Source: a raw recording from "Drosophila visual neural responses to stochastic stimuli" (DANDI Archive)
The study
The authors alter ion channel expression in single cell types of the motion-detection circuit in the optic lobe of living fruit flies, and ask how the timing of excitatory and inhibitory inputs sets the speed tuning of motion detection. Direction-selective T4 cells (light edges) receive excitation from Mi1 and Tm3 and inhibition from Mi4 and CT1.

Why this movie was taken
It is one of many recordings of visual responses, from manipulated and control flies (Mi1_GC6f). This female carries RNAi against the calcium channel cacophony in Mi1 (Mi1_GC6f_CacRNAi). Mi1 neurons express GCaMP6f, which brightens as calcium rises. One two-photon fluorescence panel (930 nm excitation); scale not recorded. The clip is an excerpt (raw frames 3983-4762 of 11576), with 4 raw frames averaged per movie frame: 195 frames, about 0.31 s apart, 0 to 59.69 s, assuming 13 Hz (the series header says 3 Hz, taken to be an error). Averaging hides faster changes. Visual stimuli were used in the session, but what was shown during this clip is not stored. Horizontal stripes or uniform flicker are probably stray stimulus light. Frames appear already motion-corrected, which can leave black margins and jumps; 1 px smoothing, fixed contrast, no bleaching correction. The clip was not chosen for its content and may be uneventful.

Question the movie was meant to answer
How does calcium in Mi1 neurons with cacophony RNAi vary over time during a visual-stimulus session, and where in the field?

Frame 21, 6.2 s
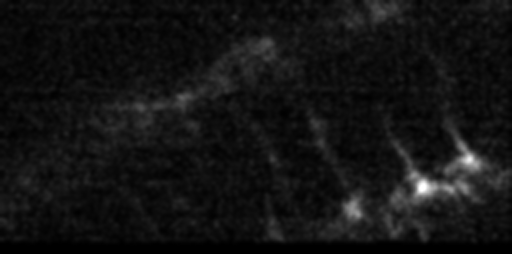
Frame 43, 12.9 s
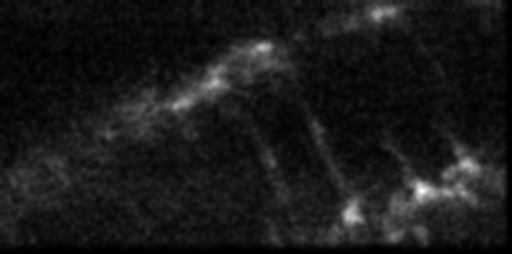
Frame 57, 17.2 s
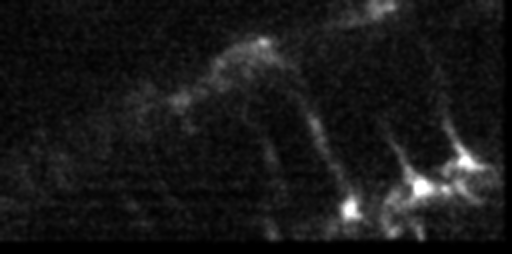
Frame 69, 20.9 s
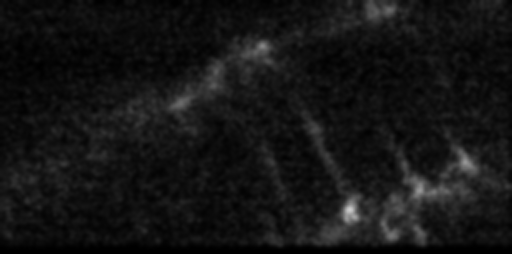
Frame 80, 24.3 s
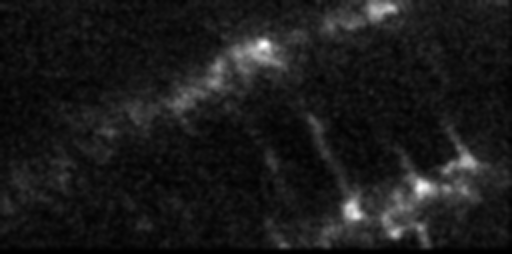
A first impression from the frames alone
Band and node calcium favour opposite halves of a ten-second stimulus cycle. Frames: stripes begin near 4.6, 14.8, 24.6, 34.8, 44.8 and 54.8 s, and the middle of the band fades after all six onsets. The two main nodes are often high while it is faint (8.3, 18.5, 39.1, 49.2 and 57.8 s) and low while it is stronger (42.5, 44.3 and 52.6 s). They are bright together at 1.5, 3.7, 20.3 and 33.8 s, so the opposition is not obligatory. Knowledge: Mi1 is an ON cell expected to share its sign across layers. Inference: neighbouring columns see different light, layers handle calcium differently, or tissue tilts on the cycle. One fly cannot assign the split to the knockdown.

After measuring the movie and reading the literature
Two Mi1 layers favour different stimulus halves
In one fly watching a display that alternates about every five seconds, one layer of Mi1 nerve-cell branches dims in the half with stray light while bright spots in the other layer tend to brighten, but it is not settled whether this reflects cells seeing different light, a difference between layers, or tissue movement.

What was not shown comes first. No stimulus log, structural channel or depth signal exists, so cause cannot be tested directly. The test that would make this a column effect, matching of the two ends of one Mi1 fibre, failed in the main movie: own ends matched best in 1 of 3 fibres.

What is seen: background stripes alternate every 10 s. The band middle falls in 5 of 6 striped halves and nodes A and B rise in 5 of 6 each. Node-minus-band contrast is higher in 6 of 6, beyond autoregressive noise (0 of 3000 surrogates). Raw traces are not opposed (r = 0.07), and node C alone is not significant (p = 0.18). The tissue shifts on the same cycle. At matched positions the band effect is about -0.22, node B +0.16 and node A only +0.06. The band half is sturdy; the node half is partly motion.

Mi1 cells run across layers, so the question is whether the split belongs to columns or layers. Evidence is mixed. For columns: across five movies, fibre ends matched their own partner in 9 of 19 cases against 5 expected (p = 0.04), and one column in a second knockdown fly ties both layers together (0.90, or 0.84 without motion) while its neighbour differs. That column was picked after seeing the map, and its fly moves strongly with stripes (r = -0.64). For layers: the diffuse layer was lower than the distinct-node layer in 10 of 10 fibres in three flies, one a control, with or without motion terms. A control with the strongest cycle shows no such offset (2 of 4). Diffuse patches may simply blend many columns.

I put local light differences between columns, with blended band patches, at about 45%, layer-dependent calcium at 25% and motion at 25%. The texture test could not separate motion from activity. Sign-opposed fibres appear in 4 of 7 from two knockdown flies and 0 of 7 from two controls, too few and too unmatched to blame cacophony.

The source paper was not readable. The nearest paper opened, PMC13211874, reports sustained Mi1 responses to light, so slow changes across a five-second half are expected; the passages read compare no Mi1 layers. Averaging cannot make the cycle, but single-plane imaging, smoothing and motion correction could shape the split. What remains is a tentative layer offset.

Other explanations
LAYER-DEPENDENT CALCIUM within a column, about 25%. For: node layer above diffuse layer in 10 of 10 fibres from three flies (main, rec_15982565, rec_15982252), also after motion terms. Against: 2 of 4 in control rec_15982402, the movie with the strongest cycle; few fibres, hand traced, diffuse patches may contain other columns, and layers were matched across movies by appearance only.

TISSUE MOTION, about 25% as main cause, likely a partial one. For: 26-51% of regional variance in the main movie; in rec_15982565 the margin tracks stripes at r = -0.64 and motion explains 53% of its key band patch. Against: effects shrink but persist at matched positions; rec_15982402 has a strong cycle with no bottom margin and little residual shift. The texture test does not discriminate: on versus off similarity 0.972 equals the similarity across shifts. Axial motion untested.

CACOPHONY KNOCKDOWN, under 5%. Sign-opposed fibres occur in 4 of 7 (two RNAi flies, raw) and 0 of 7 (two control flies), but flies, fields and stimuli are not matched.

STRAY LIGHT, under 3%: background 91.5 versus 91.0.

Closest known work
Nearest opened: PMC13211874 (matching passages). Mi1 with GCaMP6f gives a transient then a sustained plateau to full-field light, returns to baseline at light off, and was mapped with independent 5-degree ternary bars. Same: cell, indicator, responses lasting through a light step. Differs: trial averages from axon terminals; the passages read show no comparison of two Mi1 layers, no opposed column groups and no cacophony RNAi. Left as new: only a tentative layer offset in ongoing fluorescence.
PMC6079023 (opened in part): Mi1 calcium falls when L1 is activated; layers 8-10 pooled, ex vivo, so no layer comparison.
PMC13643278 (opened in part): channel distribution; endogenous Cacophony tagging failed; no Mi1 calcium comparison in the passages read.
PMC11450186 (opened in part): nothing useful on Mi1.
PMC5435463, PMC7655108: not opened.

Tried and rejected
My first draft took the split as columnar and said layer opposition repeats in no other movie; the fibre tests did not support that, so I narrowed it. Fibre ends in control rec_15982246: own best in 1 of 5 (2 of 5 with motion removed); control rec_15982252: 1 of 3. Neighbouring patch in rec_15982565 rises in only 4 of 6 cycles. Circular shift: observed 1.58, maximum 2.06 at 0.6 s. First registration failed, redone. rec_15982252 has large residual x shifts (sd 6 px), so it carries less weight.

Processing: averaging four frames (0.31 s) cannot create a 10 s cycle. No projection is recorded. Smoothing and single-plane imaging can mix columns, stored motion correction can leave position effects, and the excerpt gives only six cycles. Clipping is at most 4% of samples in a region.

